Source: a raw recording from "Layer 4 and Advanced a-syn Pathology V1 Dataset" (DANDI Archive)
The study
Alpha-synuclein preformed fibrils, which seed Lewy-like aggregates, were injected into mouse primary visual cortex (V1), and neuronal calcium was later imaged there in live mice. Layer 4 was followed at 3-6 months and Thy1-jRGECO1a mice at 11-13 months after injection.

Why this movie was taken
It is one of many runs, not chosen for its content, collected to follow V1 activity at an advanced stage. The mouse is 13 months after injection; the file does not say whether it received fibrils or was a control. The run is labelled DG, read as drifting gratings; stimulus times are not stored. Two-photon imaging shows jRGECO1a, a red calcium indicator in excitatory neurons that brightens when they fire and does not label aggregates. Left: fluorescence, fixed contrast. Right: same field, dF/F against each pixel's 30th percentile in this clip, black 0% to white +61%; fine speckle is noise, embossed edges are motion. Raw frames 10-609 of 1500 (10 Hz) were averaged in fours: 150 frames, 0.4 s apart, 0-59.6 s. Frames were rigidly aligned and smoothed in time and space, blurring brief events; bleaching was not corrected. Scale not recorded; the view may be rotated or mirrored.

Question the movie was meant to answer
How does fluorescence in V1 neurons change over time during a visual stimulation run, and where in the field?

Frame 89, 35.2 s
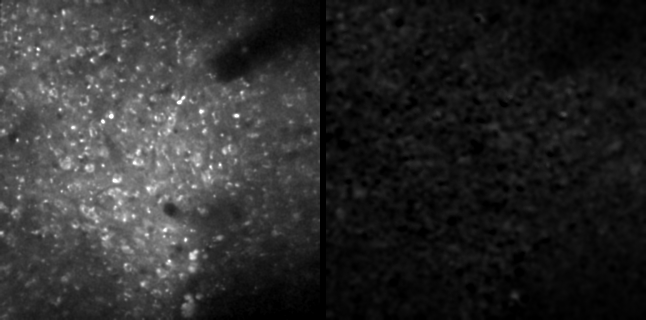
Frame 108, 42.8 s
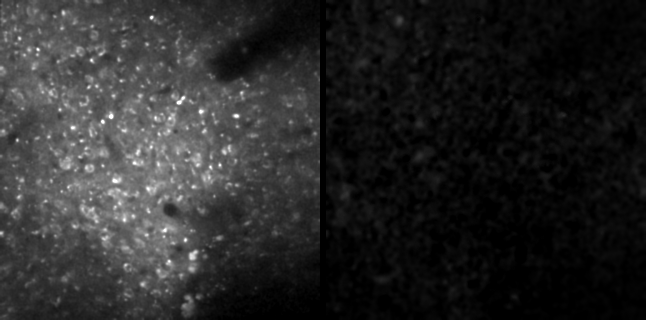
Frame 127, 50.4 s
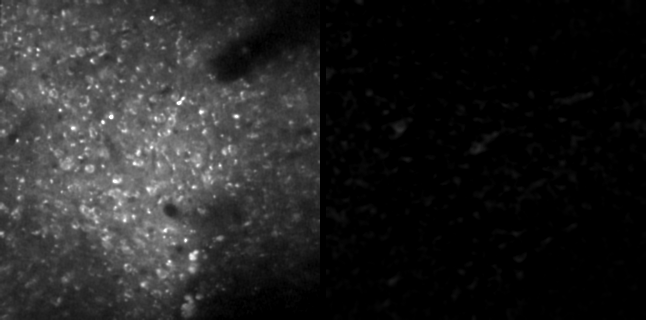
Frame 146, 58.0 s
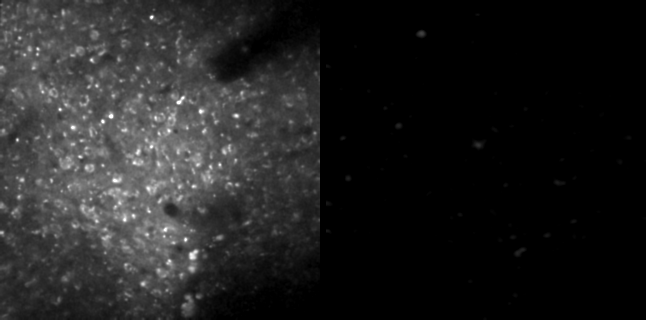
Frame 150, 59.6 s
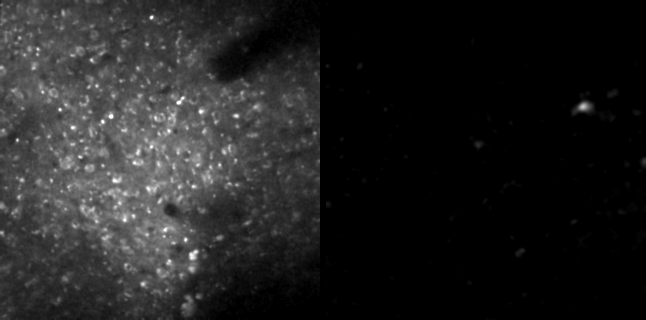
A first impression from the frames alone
Two separate sites answer in tandem about every 10 s, with the vessel-side site first or level. Read together, the notes give responses below the vessel at 31.6, 41.6, about 51.4 and 59.2-59.6 s, and in the soma right of centre at 33.2, 42.0 and 52.2 s. Three times running the two respond within about 2 s of each other, the vessel-side site never later, and the cycles are 8-12 s apart. The earlier vessel-side response at 19.6 s and the other soma's response at 5.6 s show the pairing is not absolute. A repeating stimulus block, with the cells preferring successive or similar gratings, would give this pattern. So would a recurring network sequence. The regularity is an inference from three or four cycles, and it is not certain that the 51.4 s cell is the same one. No stimulus times are stored, so this may be the best trace of stimulus timing inside the clip.

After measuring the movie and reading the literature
Two neurons' apparent ten-second tandem is chance-level
Two neurons in a mouse's visual cortex each flash several times, but their apparent paired ten-second rhythm rests on two close coincidences, one flash borrowed from a third cell and one flash left out, and is no more than chance gives in this clip.

The decisive checks, autocorrelation over all 1500 raw frames and alignment to the stimulus log, cannot be run here. Within the 60 s clip, two of the three claimed tandem cycles exist and nothing about them exceeds chance.

Two neurons do brighten repeatedly. A cell below the oblique vessel (V) rises at 19.6, 31.6, 39.6-40.0 and 41.6 s, and strongly from 59.2 s to the clip end, with a weaker rise at 17.2 s. A cell right of centre (S) rises at 5.6, 33.2, 42.0 (weakly) and 52.4 s. The flashes are round, cell-sized and survive local background subtraction; that they are spikes is inferred.

The tandem fails on the pixels. The event near 51.2 s belongs to another cell about 19 px away, while V is flat; the first reader named this as a refutation. V's flash at 39.6-40.0 s, as strong as that at 41.6 s, was left out. What remains is two pairings with unequal lags of 1.6 and 0.4 s, the second a single averaged frame.

Their cross-correlation (0.20) has p = 0.25; circular shifts of V give as many pairings with p = 0.27; 5 of 240 ordered pairs look equally tandem against 1-8 by chance. The cross-correlation has power: planted three-cycle tandems are found in 70% of trials at +15% and all at +20%. Against this reading, V's five flashes cluster at exactly 10 s (p = 0.026) and S's near that range (p = 0.068 after scanning); V's falls to p = 0.17 when 8-12 s is scanned.

Nor is such pairing a mark of gratings: 53 of 1980 pairs in the same mouse's spontaneous run show it, above its null of 19-43. That excess is real co-activity of some kind in that one run; its cause is untested. In two of four grating movies the field mean is best fitted by 4.0 s, in neither of two spontaneous ones, but the support is uneven and this movie does not show it. It is a lead about stimulus timing, not a finding.

Processing matters. Averaging four frames and 1-2-1 smoothing blur order below about 0.8 s. The 60 s excerpt cuts V's last flash and hides any partner. The uncorrected fall of the field from 1.45 to 0.91 of its median darkens the late dF/F panel, which makes late isolated events conspicuous and early ones easy to miss. Single-plane imaging could merge signal from above or below. None of this creates the flashes: residual motion is at most 0.4 px and saturation about 0.1% of pixels.

The nearest opened paper, PMC8376248, reports variable single-cell responses and sub-second-scale sequences in V1; nothing new is left here. Treatment is unknown, so synuclein pathology is not addressed.

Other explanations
(a) Stimulus-locked responses of cells preferring successive or similar gratings, about 12%. For: it is labelled DG; V's clustering above; 2 of 4 DG movies have a best field-mean period of 4.0 s and 0 of 2 spontaneous runs do, and V at 19.6, 31.6, 39.6 and 59.6 s is spaced by multiples of 4 s. Against: V's 4 s locking is 0.60 (null 95% 0.76); this movie's field mean prefers 4.65 s after 12 s (8.95 s whole clip), not 4 or 10; population events have vector strength 0.04 at 10 s (0.36 after 12 s); tandem-like pairs exceed chance only in a spontaneous run. The 4 s lead itself is uneven: in rec_16238701 it is best in 1 of 4 quadrants and p 0.061 against an AR(2) null, though its 2 s harmonic is strong; in rec_16238477 it is within 0.05 s of best in 4 of 4 quadrants, but the scan-wide p is 0.07. (b) Recurring network sequence V then S, about 2%. For: V is not later in the two real pairs, and the spontaneous run has excess pairs. Against: lags differ (1.6 and 0.4 s), p 0.25-0.27, most events unpaired. (c) Common field-wide fluctuation as the whole account, about 3%: detrended field mean near the event is above 0.8 sd for 3 of 6 V events and 2-3 of 4 S events against 38% of random times, so weak. At 41.6/42.0 s both coincide with a brightening (1.2 sd); at 31.6 s it is only 0.3 sd. (d) Processing artefact: see full report; does not make the events, can distort their timing and visibility.

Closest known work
Nearest opened: PMC8376248 (passages): two-photon imaging in awake mouse V1, 2 s gratings with 1-5 s gaps; ensembles, temporal sequences within about 1 s in spontaneous and evoked activity, single-neuron responses variable across repeats. Same: sparse, variable co-firing. Differs: GCaMP6, many cells and trials, no two-cell 10 s cycle. Nothing is left as new once this is set beside a chance-level pairing. PMC6181368 (opened, passages): Thy1-jRGECO1a responses to gratings in 8 directions; same indicator and stimulus class; anaesthetised mice, known stimulus times. PMC8643497 (opened, passages): 9 months after striatal fibrils, increased activity and whisking-related pairwise correlation in somatosensory cortex; other area and indicator, group statistics, and this mouse's treatment is unknown. PMC7018721 (not opened, abstract): sparse, variable V1 responses to natural images.

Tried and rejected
Could not be run: full 1500-frame autocorrelation and cross-correlation, and alignment to a stimulus log (neither is available). Ten-second period in V, S, population events and field mean: no support beyond the clustering values reported. An AR(2) spectrum gave nominal 10 s values in this movie (p 0.02), in the spontaneous run of the same mouse (0.018) and in rec_16238641 (0.031), with scan-wide p 0.32, 0.17 and 0.14; not relied on. A 4 s clock as the explanation of V: suggestive spacing only. Following the cells into other runs of mouse 1160: registration error 0.40-0.46 and visibly different fields. My first draft said both pairings sit on field-wide brightenings; a check shows this holds for 41.6/42.0 s and barely for 31.6/33.2 s, so it was narrowed.

